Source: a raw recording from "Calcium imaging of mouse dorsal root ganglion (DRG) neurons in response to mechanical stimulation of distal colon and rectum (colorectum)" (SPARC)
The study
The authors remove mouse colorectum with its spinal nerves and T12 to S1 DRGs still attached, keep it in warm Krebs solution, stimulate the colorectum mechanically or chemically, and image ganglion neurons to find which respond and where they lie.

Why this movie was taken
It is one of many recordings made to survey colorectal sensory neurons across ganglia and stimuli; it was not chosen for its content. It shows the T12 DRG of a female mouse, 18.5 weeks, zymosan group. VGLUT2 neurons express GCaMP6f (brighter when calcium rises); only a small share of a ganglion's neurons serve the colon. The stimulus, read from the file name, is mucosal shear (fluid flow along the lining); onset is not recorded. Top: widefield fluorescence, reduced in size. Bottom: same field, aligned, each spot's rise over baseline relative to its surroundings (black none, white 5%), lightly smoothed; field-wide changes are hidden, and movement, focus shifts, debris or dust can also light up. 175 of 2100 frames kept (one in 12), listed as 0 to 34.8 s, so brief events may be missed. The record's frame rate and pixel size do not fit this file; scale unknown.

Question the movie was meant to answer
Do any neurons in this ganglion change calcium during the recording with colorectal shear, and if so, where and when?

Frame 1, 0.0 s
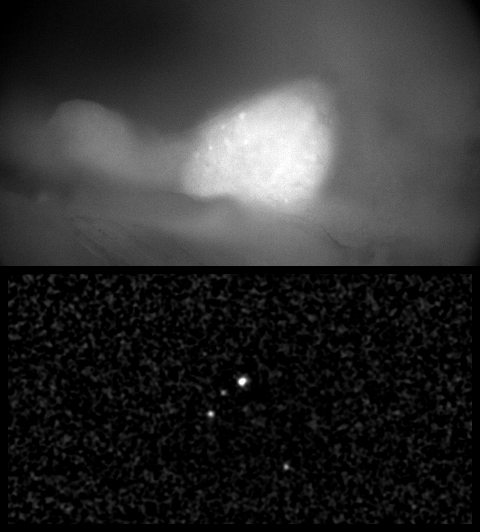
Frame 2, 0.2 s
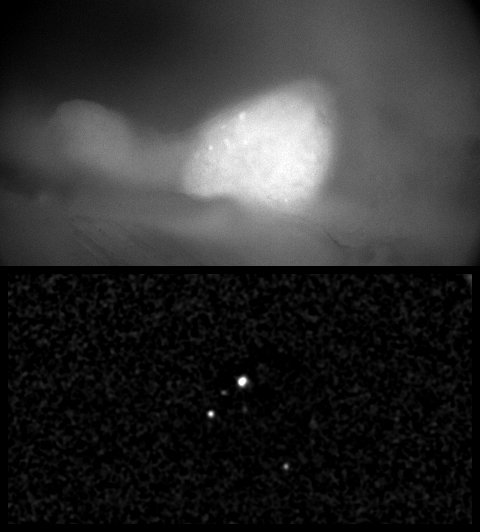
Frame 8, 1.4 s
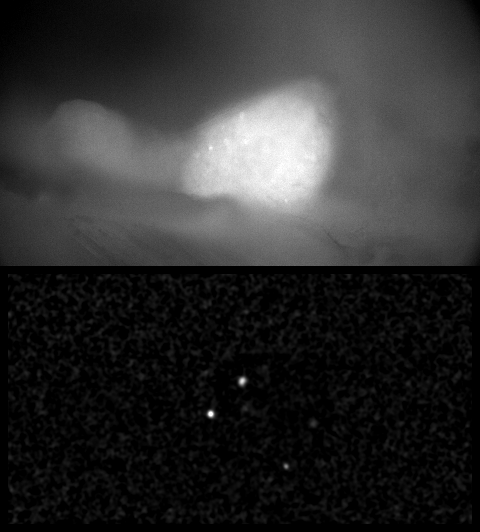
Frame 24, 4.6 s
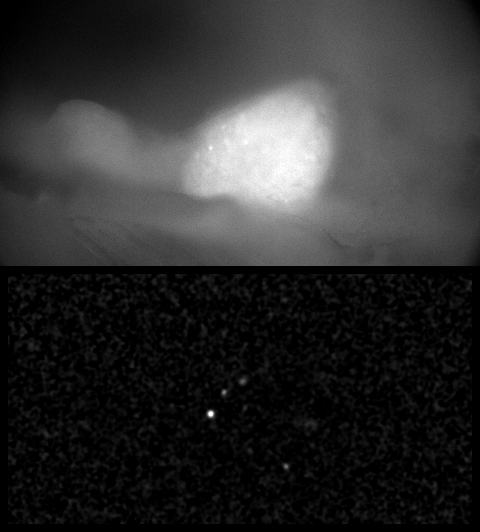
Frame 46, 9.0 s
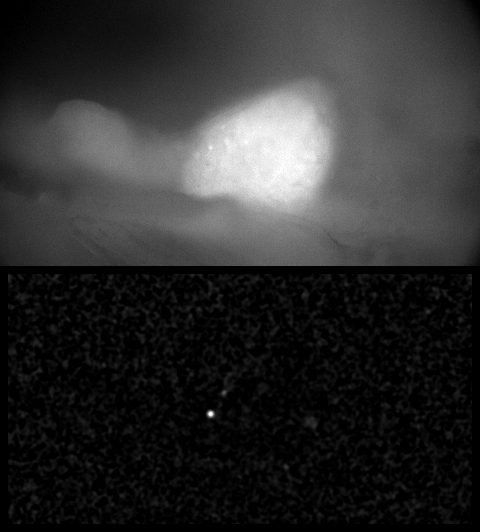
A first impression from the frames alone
Two distant neurons share a slow on-off-on envelope. Seen: both somata are raised at the start, both sit near background through the middle of the record, and both return to their own places late (far at about 25 s, lower-margin at about 27.4 s) and fade by about 33 s. The lower-margin cell leaves first in the first episode and joins later in the second. The notes describe these as separate events. Inference: a common slow input, such as two passages of flow or two colon contractions reaching afferents with different thresholds, would give the weaker cell the shorter window inside the stronger cell's episode. The top neuron keeps bursting through the shared gap, which argues against loss of focus everywhere. A simple tilt would tend to move opposite margins in opposite directions. With only two episodes, coincidence or a slow axial drift remains possible.

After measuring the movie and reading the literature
Shared rhythm of two neurons: probably coincidence
Two sensory neurons on opposite edges of a mouse ganglion brighten together twice in one recording, but in the one other recording where both are clearly active they go separate ways, and equally good matches arise by chance between unrelated recordings.

First, what could not be tested: stimulus times are not logged and the full-rate frames are not available, so the cause of either cell's activity is unknown. The claim below concerns one pair of cells in four same-plane movies of one ganglion, nothing wider.

Seen: the pattern is really in this recording. In the registered fluorescence, independent of the dF/F panel, the far cell is about 9-10% above its surround for 10 s, near background around 16-23 s, and up again by about 9% at 27 s. The lower-margin cell is up 3-4% at the start, fades by 10-15 s, and returns weakly (1.5-2%) from about 27.5 s. None of 77 inactive bright points follows the far cell as closely (r = 0.78). The lower cell's second rise starts with a drift of about 0.3 pixel, but imposing such shifts changes it by at most 0.08%. Axial movement was only tested indirectly.

The proposed common input is not supported. In the three other same-plane movies, aligned within 0.2 pixel, the same cells give r = -0.27, -0.18 and +0.05: 0 of 3 repeat. Only one of these is decisive, the other shear run, because both cells are active there. Far is up in the first 6-8 s and near 28 s; lower is up at about 5-10, 15-22 and after 31 s. Joint activity is 0.09 against 0.12 expected and no lag within 10 s restores a match. In one distension run lower bursts above 5% with far flat.

A match this good is also easy to get. Among 963 pairs of different cells from different movies, 35 (3.6%) correlate as strongly; within movies 15 of 329 (4.6%) do. This pair is the best of 36 in its movie, and the best of 36 between-movie pairs reaches its r 74% of the time.

Evidence against coincidence: the circular-shift p is 0.006; 17 within-movie pairs beat all their tested shifts against about 5.6 expected; and far's trace finds 0 of 43 equal matches in other movies. The between-movie null also reuses cells and similar stimulus programs. I therefore put coincidence at about 80% and a shared input at about 12%.

The nearest paper, PMC7991386, and the record report single-neuron responses without pair analysis in the passages read. Spontaneous activity of single DRG neurons is known; clustered firing of adjacent neurons after injury is different. Nothing established here is new. A one-cell lead remains: far was active in 2 of 2 same-plane shear runs and silent in 2 of 2 distension runs, but was already active at frame 1.

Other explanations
1. Common slow peripheral input with different thresholds, about 12%. For: r = 0.77, weaker cell nested in the stronger one's second episode, 0 of 43 cross-movie matches for far. Against: in the only other run with both active they alternate, and lower bursts above 5% with far silent in Lyr2_5, so a fixed threshold order fails. A run-specific input is not excluded; no stimulus log.
2. Focus or motion, about 4%. For: the drift from about 27.5 s coincides with lower's second rise. Against: inactive points within 40 px are flat apart from one that slowly declines; imposed 0.3 px shifts change lower by 0.08% or less and far by 0.4% or less; far rises about 3 s before the drift. Axial movement was tested only indirectly.
3. Processing or display artefact, about 1%: the envelopes are in the registered top panel independently of the dF/F panel.
4. Ganglion-level coupling or clustered firing, about 3%. Against: opposite margins with silent points between, and the pairing does not persist.

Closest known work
Nearest: PMC7991386 (opened): same preparation and stimuli, single-neuron responses and classes; no pair co-variation in the passages read. PMC6513768 (opened, keyword passages): 791 lumbosacral colorectal afferents in four classes including shear-only mucosal; other ganglia, no shared envelope in the passages read. PMC11017743 (opened, keyword passages): spontaneous activity of single DRG neurons in inflammation, in vivo L4 with GCaMP6s; makes ongoing separate activity ordinary. PMC12140901 (opened, keyword passages): clustered firing of adjacent DRG neurons after nerve injury, tied to vessel movement; here the cells are far apart and the pairing does not repeat. Left as new: nothing established beyond a description of one pair in one recording.

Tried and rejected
Lateral drift as the cause: rejected by imposed shifts and flat inactive points. Bleed-through from the active cell at (191,286): r with lower = -0.33, -0.22, -0.23, -0.52. A fixed lag: rejected in Lyr2_6_S. Averaging or excerpting: keeping one frame in 12 hides brief spikes and could turn bursts into apparent plateaus, and temporal smoothing raises r slightly (0.77 to 0.81 with heavier smoothing), but neither would create separate multi-second rises in two spots and not in 77 others; widefield projection may add out-of-focus light, and the local surround was divided out. The short 35 s excerpt, holding two episodes, is what makes a chance match easy. Displacement as a stimulus clock: clear plateaus in distension runs and a step at about 7-11 s in Lyr2_6_S, only a blip at about 6 s in the main movie, so its stimulus time stays unknown. Not testable: full-rate frames, valve log, Lyr1 movies (other plane).

